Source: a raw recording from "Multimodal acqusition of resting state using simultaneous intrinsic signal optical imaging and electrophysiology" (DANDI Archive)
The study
The sensorimotor cortex of two anesthetized squirrel monkeys was recorded at rest over 35 sessions, with intrinsic signal optical imaging and a 32-channel linear electrode array at the same time. The paired data allow spontaneous blood-related fluctuations to be compared with local neural activity.

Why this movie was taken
It is one recording of that collection, not chosen for what it shows, and may be uneventful. Adult male monkey W, array in motor/premotor cortex, no stimulus. Left panel: still, contrast-stretched reference photo of the surface vessels, repeated in every frame. Right panel: label-free change in reflected 630 nm light (dR/R), fixed contrast from -0.048% (black) to +0.048% (white). Mid-gray is no change; darker usually means more deoxygenated hemoglobin, brighter less: a slow, indirect sign of neural activity, without single-cell resolution. Harsh black-and-white speckle is likely glare, electrode or noise. The clip runs 0 to 159 s (160 frames, about 1 s apart), from raw frames 1077-1396 of 1810 (2 Hz), averaged in pairs and smoothed by 0.7 px. The authors had already processed the data, apparently filtering to slow fluctuations; no motion correction was added. Scale not recorded; the view may be rotated or mirrored. The electrical recording is not shown.

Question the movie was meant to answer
Does reflectance over the cortical surface and its vessels change without a stimulus, and if so where and over what times?

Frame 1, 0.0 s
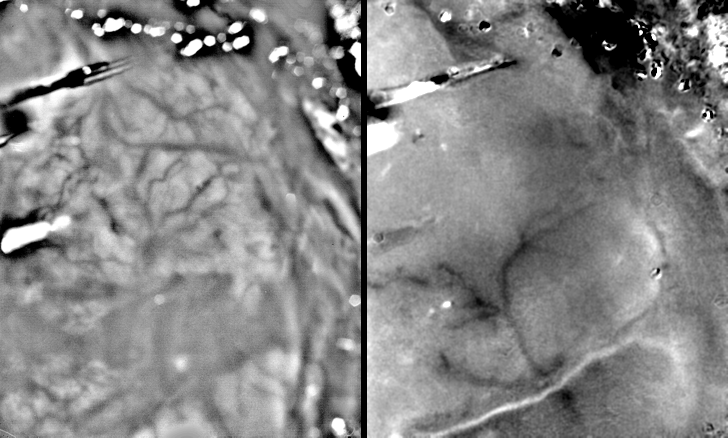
Anesthetized motor and premotor cortex is seen here through its blood. Pial arteries feed penetrating arterioles and a capillary bed, and veins carry the blood back over the surface. Neurons and astrocytes set local oxygen use and signal to arteriolar smooth muscle and capillary pericytes. In other work, activity raises deoxyhemoglobin, sometimes briefly, before extra inflow washes it out. Arterioles also oscillate on their own near 0.1 Hz, and breathing, blood pressure and anesthetic depth shift the whole bed. At 630 nm deoxyhemoglobin absorbs far more than oxyhemoglobin, so reflectance mainly follows oxygenation, with some blood volume. With no stimulus, the recording asks which spontaneous changes are local and which are shared.

The cortex is already uneven at this moment. A branching vessel tree is darker than its baseline, which suggests more deoxygenated blood and probably marks draining veins. The long vessel it approaches is brighter, suggesting fresher blood or less of it, although a slight shift of its walls could also lighten it. The parenchyma differs too: a diffuse darker patch lies beyond the electrode tip, while tissue on the electrode-shaft side is paler. One frame cannot tell whether that patch reflects local neural activity or a passing vascular fluctuation.

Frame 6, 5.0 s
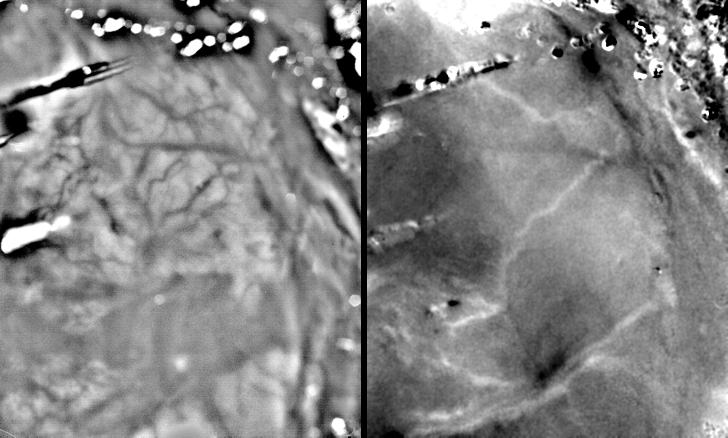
Two neighboring vessel systems have changed differently within five seconds. The dark vessels of 0 s, a trunk and the curved branch feeding it, faded to near their surroundings by 3-4 s without turning clearly pale. Meanwhile a separate kinked vessel just beside the curved branch, not dark along its margin-side half at 0 s, turned pale: the end nearest the craniotomy margin led (1-2 s) and the rest followed toward the bend (3-5 s). The arch near the electrode tip paled too. I will call the kinked vessel the tree, and keep it apart from the curved branch and trunk.

The curved branch and trunk remain the better vein candidates. The tree and arch could be pial arteries whose smooth muscle is constricting, leaving less blood in each segment, or veins receiving fresher blood. The reference photo shows both systems as dark lines, so it does not settle the matter.

Tissue beside the shaft darkened while the patch beyond the tip largely cleared, and a spot where the trunk reaches the lower long vessel darkened strongly. The average over the whole view hardly moves, as if the shared signal had been removed, and that forces some opposite changes elsewhere (PMC4923135). A body-wide shift therefore cannot be ruled out, nor can a neural cause be shown.

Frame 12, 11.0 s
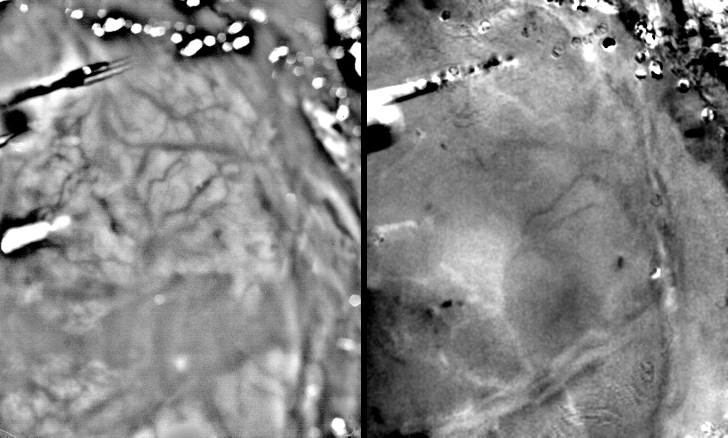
The kinked tree has swung from pale to dark in about six seconds, as expected if a pial artery constricted and then relaxed. Its paleness was lost at about 7 s and it was darkest at 9-10 s; the end nearest the craniotomy margin led the bend by about half a second to a second. Relaxing smooth muscle would widen the vessel and add absorbing blood. In anesthetized rat cortex, vasomotion near 0.1 Hz can run along surface arteries as a wave of this kind (PMC12715225). One swing does not establish a rhythm here, especially as this record holds almost nothing faster than about 0.12 Hz. The curved branch beside the tree darkened more weakly, and the trunk beyond the bend stayed pale.

The parenchyma changed too. Dark tissue beside the shaft cleared from about 8 s, and a pale patch grew next to the bend by 10-11 s, probably as fresh inflow washed out deoxyhemoglobin. Its sharp edge along the trunk's course hints at a supply or drainage territory, while tissue across that edge stayed darker. The broad vessel obvious in the reference photo, plausibly a vein, stayed mildly dark without flipping. Paired light and dark edges on the lower long vessel may reflect slight motion.

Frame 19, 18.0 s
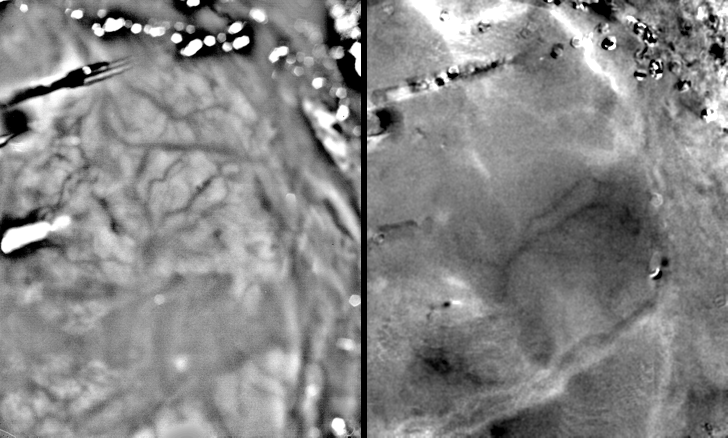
A bed on the curved branch's side of the tree has lost oxygenation, and the curved branch has darkened with it, as expected of a vein draining that bed. The tree itself behaved differently: its dark line had mostly faded by 13-15 s and its margin-side end was pale near 16 s. The curved branch, mildly dark since 10 s, and fine lines beside the tree near the bend then darkened from 16 s inside a diffuse dark territory, deepest toward the craniotomy margin. These are mainly vessels that were dark at 0 s, so they do not add a cycle to the tree. The diffuse darkening needs more deoxyhemoglobin or more blood volume in small vessels.

Neighboring territories are out of step. A dark band between the electrode tip and the bend peaked near 14 s and cleared by 16-17 s, while the earlier pale patch shrank to a streak. Cortex nearest the craniotomy margin paled from 13 s and now meets the dark territory at a fairly sharp border. Territories with different supply or drainage would explain this better than blood moving across tissue, although removal of the shared signal exaggerates such opposition; local neural drive remains possible. The broad presumed vein did change after all: its mild darkness disappeared by 16 s.

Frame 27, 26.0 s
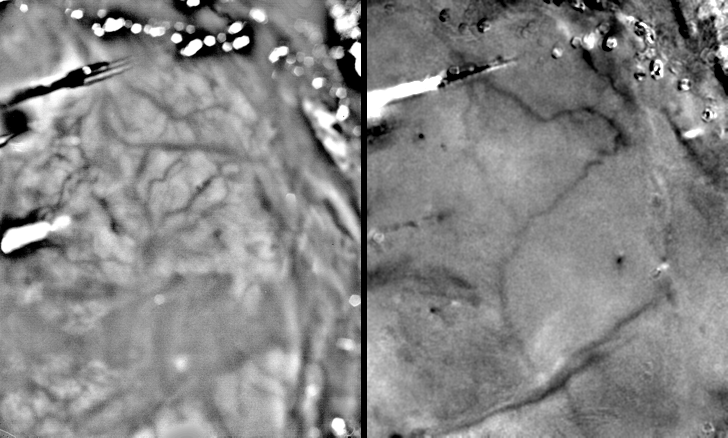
The tree and arch have taken over the dark phase from the curved branch, while the tissue between them has evened out. The tree's margin-side end and the arch lost their pallor near 21 s and both were darkest at about 25 s. The curved branch and the dark territory beside it faded over the same seconds and were nearly gone by 25 s. The trunk beyond the bend stayed dark through both phases, deepest near 24 s, so it may carry an artery and a vein side by side. The pale patch between the electrode tip and the bend peaked around 22-23 s, then settled. The vessel at the craniotomy margin darkened from 21 s, and the lower long vessel darkened from its margin end, along most of its length by 26 s.

If the tree and arch are pial arteries, the simplest reading is relaxation that involves both, perhaps through a common upstream supply near the margin, where the two dark lines nearly meet. Fresh inflow could offset deoxyhemoglobin in the capillary bed, leaving tissue near baseline. Darker venous blood remains possible; slight motion, suggested by the brightening electrode shaft, could contribute.

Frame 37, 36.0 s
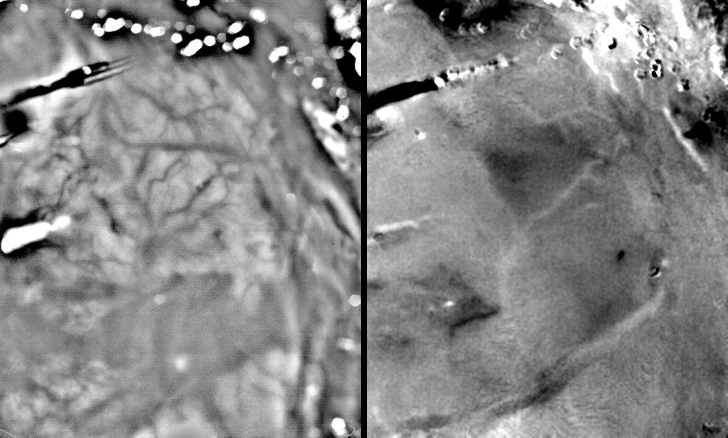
The tree and arch have swung from their dark phase to a pale one, while tissue between them darkened. Their dark lines had mostly faded by 28 s, although the arch near the electrode tip lingered. Pallor then rose almost together along the tree and the arch, within about a second (28-29 s), and was strongest at 33-34 s. Near-simultaneous change along connected vessels fits a shared influence but does not show where it began; in rat cortex vasomotion can either travel along arteries or appear along them at once (PMC12715225).

If these are pial arteries, smooth muscle is probably constricting. A patch between arch and tree began darkening at 28-29 s and became a sharp-edged wedge by 33-34 s, as expected if reduced inflow let deoxyhemoglobin build up within a supply territory. Blood passed downstream by the earlier dilation, or local neural oxygen use, could also contribute. Tissue beside the lower vessel darkened similarly, then eased by 36 s as the arch's pallor weakened. By then the tree stands out mainly because its surroundings are dark, so its own constriction may already be easing.

The electrode shaft reversed contrast at 34-36 s, so late changes may include motion; the tree's pallor came earlier.

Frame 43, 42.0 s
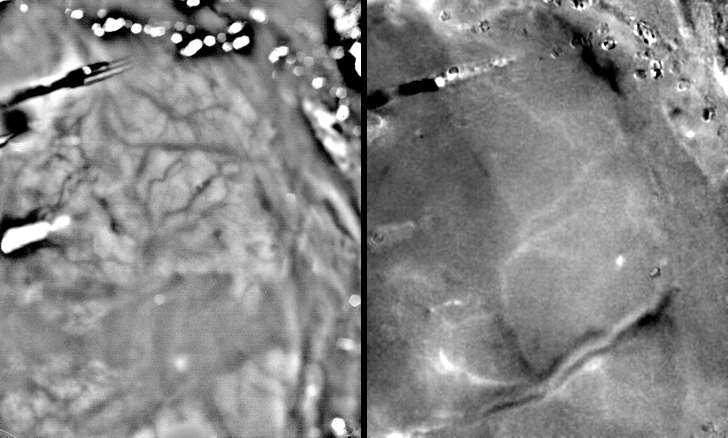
Two neighboring territories have exchanged states. The dark wedge between the arch and the tree shrank from 38 s and was gone by 41-42 s, while the tissue beside the shaft, pale at 36 s, darkened from about 40 s. Both changes met at nearly the same sharp line, where a thin dark streak appeared by 41 s, possibly a small vessel. A border that persists as its contrast reverses fits separate supply or drainage domains better than blood spreading across tissue. Whether neurons contribute remains unknown.

The tree stayed pale throughout as cortex around it lightened, so my suggestion that constriction caused the wedge is weakened: reoxygenation did not wait for the tree to reverse. Its pallor could reflect fresher venous blood instead.

Farther along, fine branches paled and joined the lower long vessel, which darkened at its margin end from 39 s. Its paired pale and dark lines could be an artery beside a vein, or slight motion.

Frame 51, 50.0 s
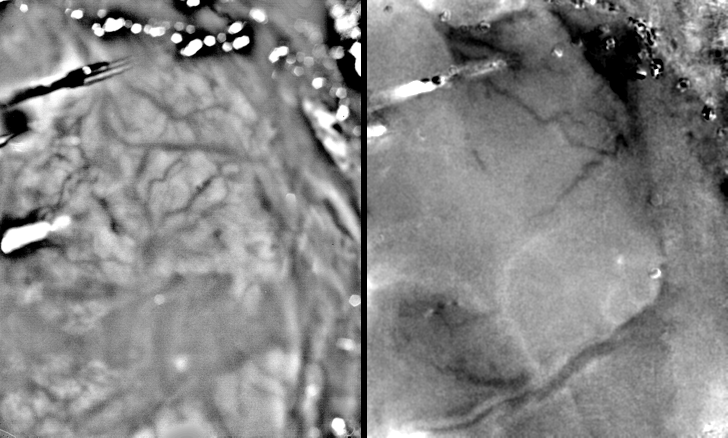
The branching tree and the arch have entered another dark phase, best explained by pial arteries dilating from a shared origin. Darkening began at 45 s in a kinked segment near the craniotomy margin, then spread outward along the tree (46-47 s) and along the arch to the electrode tip by 49-50 s, while the bend was still pale. The two dark lines now visibly converge, strengthening the idea of a common parent.

If these vessels drained toward that junction, darker venous blood should reach it last, so my fresher-venous-blood alternative at 42 s looks weaker. Cortex between the branches was briefly paler at 45-46 s, compatible with oxygenated inflow. The electrode shaft reversed contrast again, but single dark lines fit displacement poorly.

Elsewhere, the dark territory beside the shaft cleared by 49-50 s, erasing its border. The fine branches joining the lower vessel flipped from pale to dark after 47 s together with surrounding tissue, suggesting increased blood volume or deoxyhemoglobin there.

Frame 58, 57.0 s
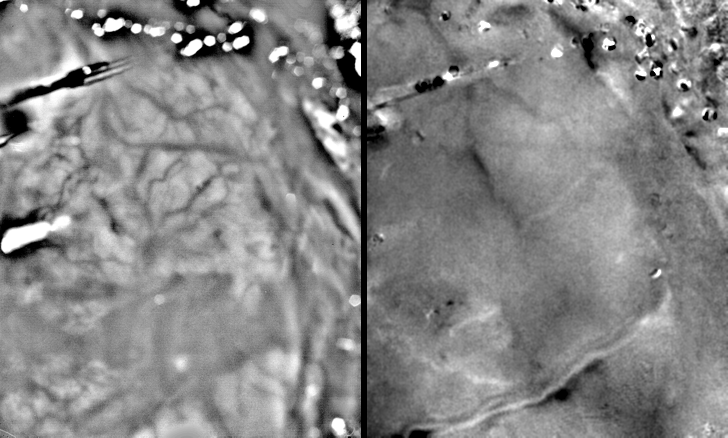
The tree and the arch have left their dark phase after only a few seconds, as expected if pial arteries are regaining tone. Recovery ran opposite to the onset: the tree lost its dark line near the bend by about 52 s and only near 54 s at its kinked end by the craniotomy margin. It was faintly pale by 54-55 s; the arch faded more slowly, leaving a weak trace. The segment that dilated first therefore stayed dark longest. Cortex around the shared junction darkened diffusely as the lines faded, deepest near 52 s, then cleared by 56-57 s. Blood volume or deoxyhemoglobin in small vessels could therefore have peaked after the arteries did, and this dark surround may itself have delayed the line's apparent recovery.

The old territorial border has reappeared. A dark streak along it strengthened from 54 s and lengthened toward the bend, while tissue beside the shaft darkened and tissue across the line paled. Its return in the same place makes a real vessel there more likely, perhaps a vein collecting deoxygenated blood from the darker side.

The lower vessel's fine branches flipped to pale by 56-57 s. Its paired edges and the electrode shaft's changing contrast still leave room for motion.

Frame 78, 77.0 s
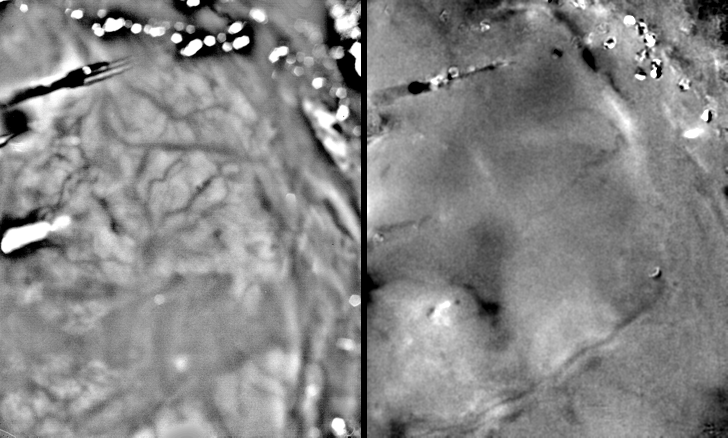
A cortical territory lost oxygenation, and the vessels along it then darkened in an order expected of venous drainage. The patch between the bend and the lower long vessel was dark by 60 s and spread by 64 s. The curved branch and the trunk then darkened together along its edge from 65 s and were darkest at 67-69 s. The kinked tree darkened beside them as a separate line, starting at the bend near 64-66 s and reaching the craniotomy margin only by 70 s, the reverse of its order at 45-50 s. Tissue first, then vessel, fits deoxygenated blood leaving that bed; in rat cortex the deoxyhemoglobin part of vasomotion also follows draining veins (PMC12715225). The bend-first order in the tree leaves room for a companion vein close against it, or for arterial dilation answering the oxygen loss.

By 74 s the lines had faded, and by 77 s the tissue beside the lower vessel was pale, probably through renewed inflow. The border streak went from darkest near 58 s to pale at 67-74 s, after shaft-side tissue cleared. This fits a collecting vein, but the shaft's simultaneous contrast reversal leaves motion possible. A separate pale territory appeared around the fine branches by 74 s, with a dark vessel along its sharp edge.

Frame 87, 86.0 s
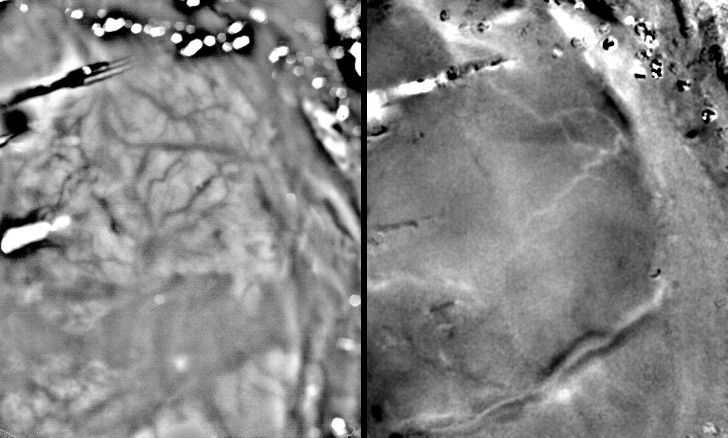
The tree and the arch have gone through another shared cycle, this time without the curved branch or the trunk, which favors pial arteries with a common parent. Both darkened sharply by 80 s and converged near the craniotomy margin, faded by 82-83 s, then turned pale by 86 s, beginning with faint lines at 84 s. The curved branch and trunk stayed close to their surroundings throughout. The vessels that darkened together at 67-70 s can therefore act independently, so they are probably of different kinds. The lower long vessel also gained a pale line, beside a dark edge.

The tissues were not alike: cortex beyond the electrode tip was dark, while the area between bend and lower vessel paled, peaking around 80-83 s. Veins draining these two beds should carry different oxygenation states, so the joint switch of tree and arch is hard to explain by drainage. More likely, smooth muscle relaxed, oxygenated inflow reached part of the bed, then tone returned.

The dark-pale boundary at 82-84 s followed the broad presumed vein, which may separate vascular territories. The pale fine-branch territory darkened by 82 s. The shaft brightened again, so motion may contribute to the paired edges.

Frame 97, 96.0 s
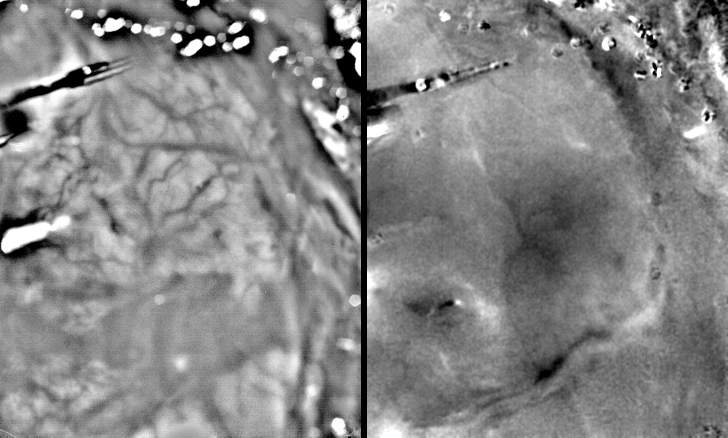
The cortex around and below the branching tree has gone through a deoxygenation that followed the pale phase of its surface vessels, as expected if pial arteries constricted and cut inflow. The tree and arch were palest at 88-89 s. Tissue near the craniotomy margin was already darkening then, and the dark territory deepened and shifted away from the margin, peaking around 93-94 s. The tree lost its far segment first and its kinked margin-side segment last. By 96 s tissue near the margin was recovering while the far side stayed dark, so the bed probably reoxygenates from its supply end.

From 93 s, thin dark branches appeared at the far edge, converging by 96 s roughly where the reference photo shows prominent vessels meeting. These are better vein candidates than the tree, probably collecting oxygen-poor blood. This sequence supports the constriction idea I weakened at 42 s, although a local rise in neural oxygen use could also contribute.

The shaft and the craniotomy margin reversed contrast too, but such a broad, drifting territory is hard to explain by motion.

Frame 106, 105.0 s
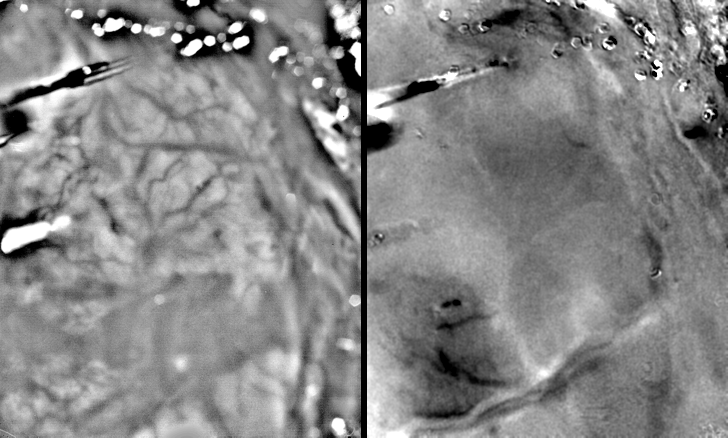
The deoxygenated territory around the branching tree recovered as the tree darkened, as expected if its pial artery dilated and restored inflow. By 98 s a dark line linked the kinked margin-side segment to the bend, and it stayed clear through 100 s while cortex on its margin side paled and the dark tissue retreated to the far side. The line faded by 104 s, perhaps leaving faint pallor by 105 s. One of the converging branches of 96 s lies along this line and is probably part of it; the others, including the curved branch, do not, and they remain vein candidates.

Neighboring beds went the other way. Tissue between electrode tip and bend, palest near 99-100 s, was dark by 105 s, beside a short dark segment of the arch. The fine-branch territory darkened from 102 s, vessels and tissue together, up to a sharp pale border, suggesting more blood volume or deoxyhemoglobin within one supply domain. The shaft reversed contrast then too, so motion may sharpen those lines but poorly explains the diffuse darkening.

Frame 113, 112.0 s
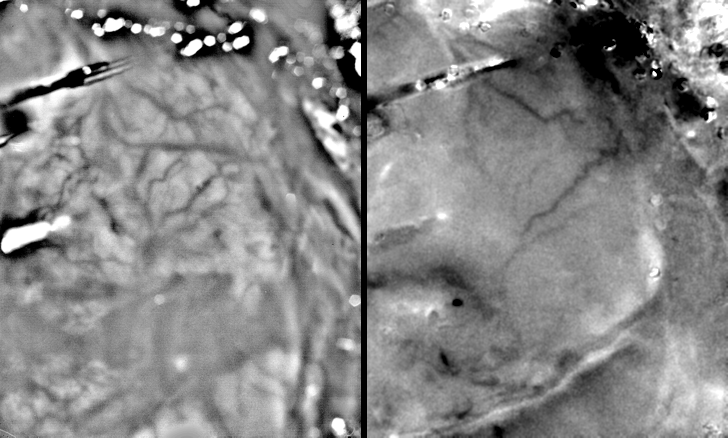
The branching tree and the arch have dilated together again, probably as smooth muscle relaxed along pial arteries with a shared parent, and the bed between them regained oxygen. That bed lost oxygenation first: the patch between electrode tip and bend deepened through 107-108 s, when only a short arch segment was dark. By 110 s both vessels were dark along most of their length, converging near the craniotomy margin, and the patch was fading. It had largely cleared by 112 s, while cortex around the junction darkened diffusely, perhaps as small vessels filled.

Tissue darkening before the vessels could also mean venous drainage, but the lines strengthened as the patch paled, which fits inflow better. The patch might reflect neural oxygen use that triggered dilation, or simply the low-flow phase of vasomotion. By 112 s a fainter second set of lines, the curved branch and the border vessel, had begun to darken beside them.

The fine-branch territory, darkest near 107 s, lightened to a mottled patchwork by 112 s, leaving a dark band along its edge. The shaft changed contrast too, so motion may exaggerate that recovery and the strong darkening at the craniotomy margin.

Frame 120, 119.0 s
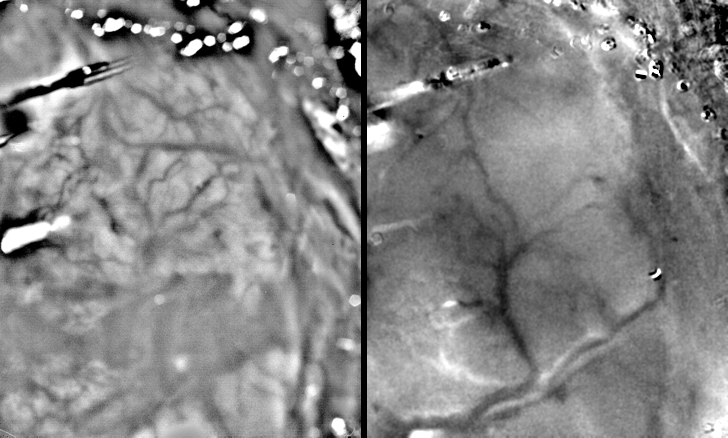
A converging vessel network has filled with darker blood just after the presumed arteries lost theirs, the clearest sign of venous drainage so far. The arch and the tree were fading from 113 s and nearly lost by 118 s, consistent with returning tone, while the bed between them stayed pale. Meanwhile the border vessel, already faint near the electrode shaft at 112 s, became continuous by 114-116 s. It meets the curved branch and fine branches at the bend, in a trunk that reaches the lower long vessel. The border vessel was darkest near 116 s and the trunk near 118 s; by 119 s the border vessel was fading but the trunk remained dark.

That order suggests deoxygenated blood, probably displaced from capillaries by the earlier inflow, passing toward the trunk. Shaft-side tissue beside the junction also darkened from 116 s and may feed it. One fine branch runs close beside the tree, as an artery and a vein may do. Arterial dilation remains possible here, and the shaft and craniotomy margin again changed contrast, but motion poorly explains a whole branching network.

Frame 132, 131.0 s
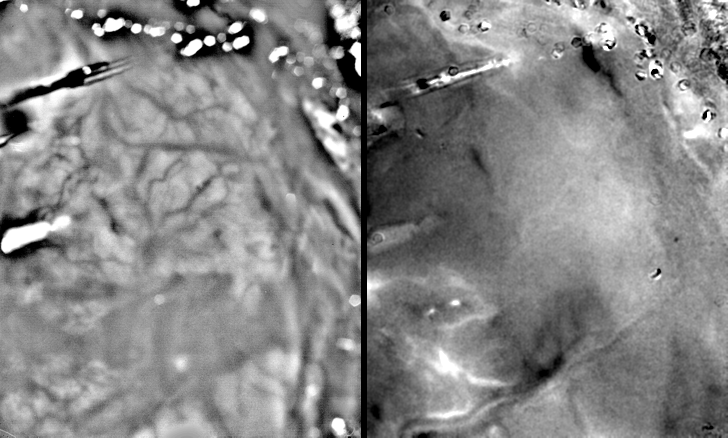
The bed around the branching tree has lost oxygenation again, but this time before its surface vessel paled, the reverse of the order at 86-96 s. The venous network faded by 123-125 s, presumably as its oxygen-poor blood cleared. Cortex near the craniotomy margin had already darkened by 121 s and was darkest near 123 s; the tree turned pale afterward, faintly at 123 s and most clearly along its kinked course at 126 s. Constriction of this presumed artery fits the pallor, but it did not visibly start the deoxygenation; unseen arterioles or local oxygen use could have. Pale line and dark bed therefore recur together without a fixed order.

Recovery again began at the margin: that tissue was pale by 129 s while the tree faded, but cortex beside the lower vessel stayed dark. There, short dark branches converged on that vessel by 129-131 s, probably veins draining the last deoxygenated region.

Shaft-side tissue darkened from 127 s, so neighboring beds remain out of step. The intense flash at the craniotomy margin, later reversing, is more likely surface fluid, glare or motion than blood oxygenation.

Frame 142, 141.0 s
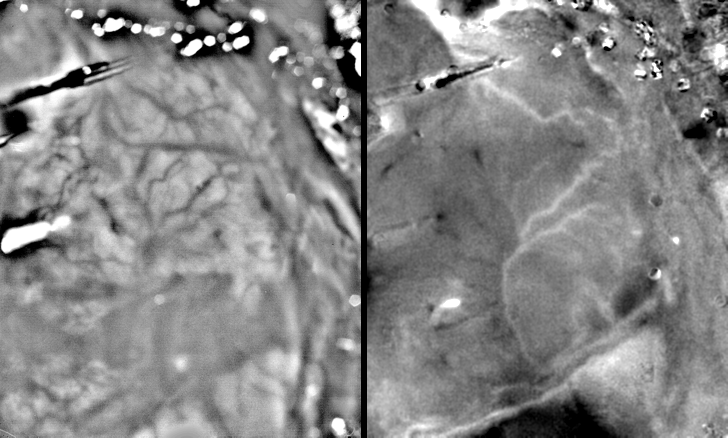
The presumed arteries have turned strongly pale while the bed between them darkened, as constriction would predict, but neighboring vessels joined them. Tissue around the tree was palest at 130-133 s. Faint lines then strengthened at the bend and along the arch nearest the electrode, reached the kinked margin-side segment by 136 s, and peaked at 138-139 s. As they brightened, tissue between arch and tree passed from pale to dark.

The curved branch, the thin border vessel and the trunk paled at the same time, along the route that carried dark blood at 119 s. Fresher capillary blood entering veins, after the bed had reoxygenated, could explain this. The trunk's pallor is only relative, however: it is no brighter than the field average and stands out against darkened flanks. Because nearly every mapped vessel changed together, a small shift of the cortex or its focus may also contribute.

Shaft-side tissue recovered after 136 s, and the dark branches by the lower vessel faded. That vessel's paired edges and the abrupt black-and-white area beyond it probably include motion or surface fluid.

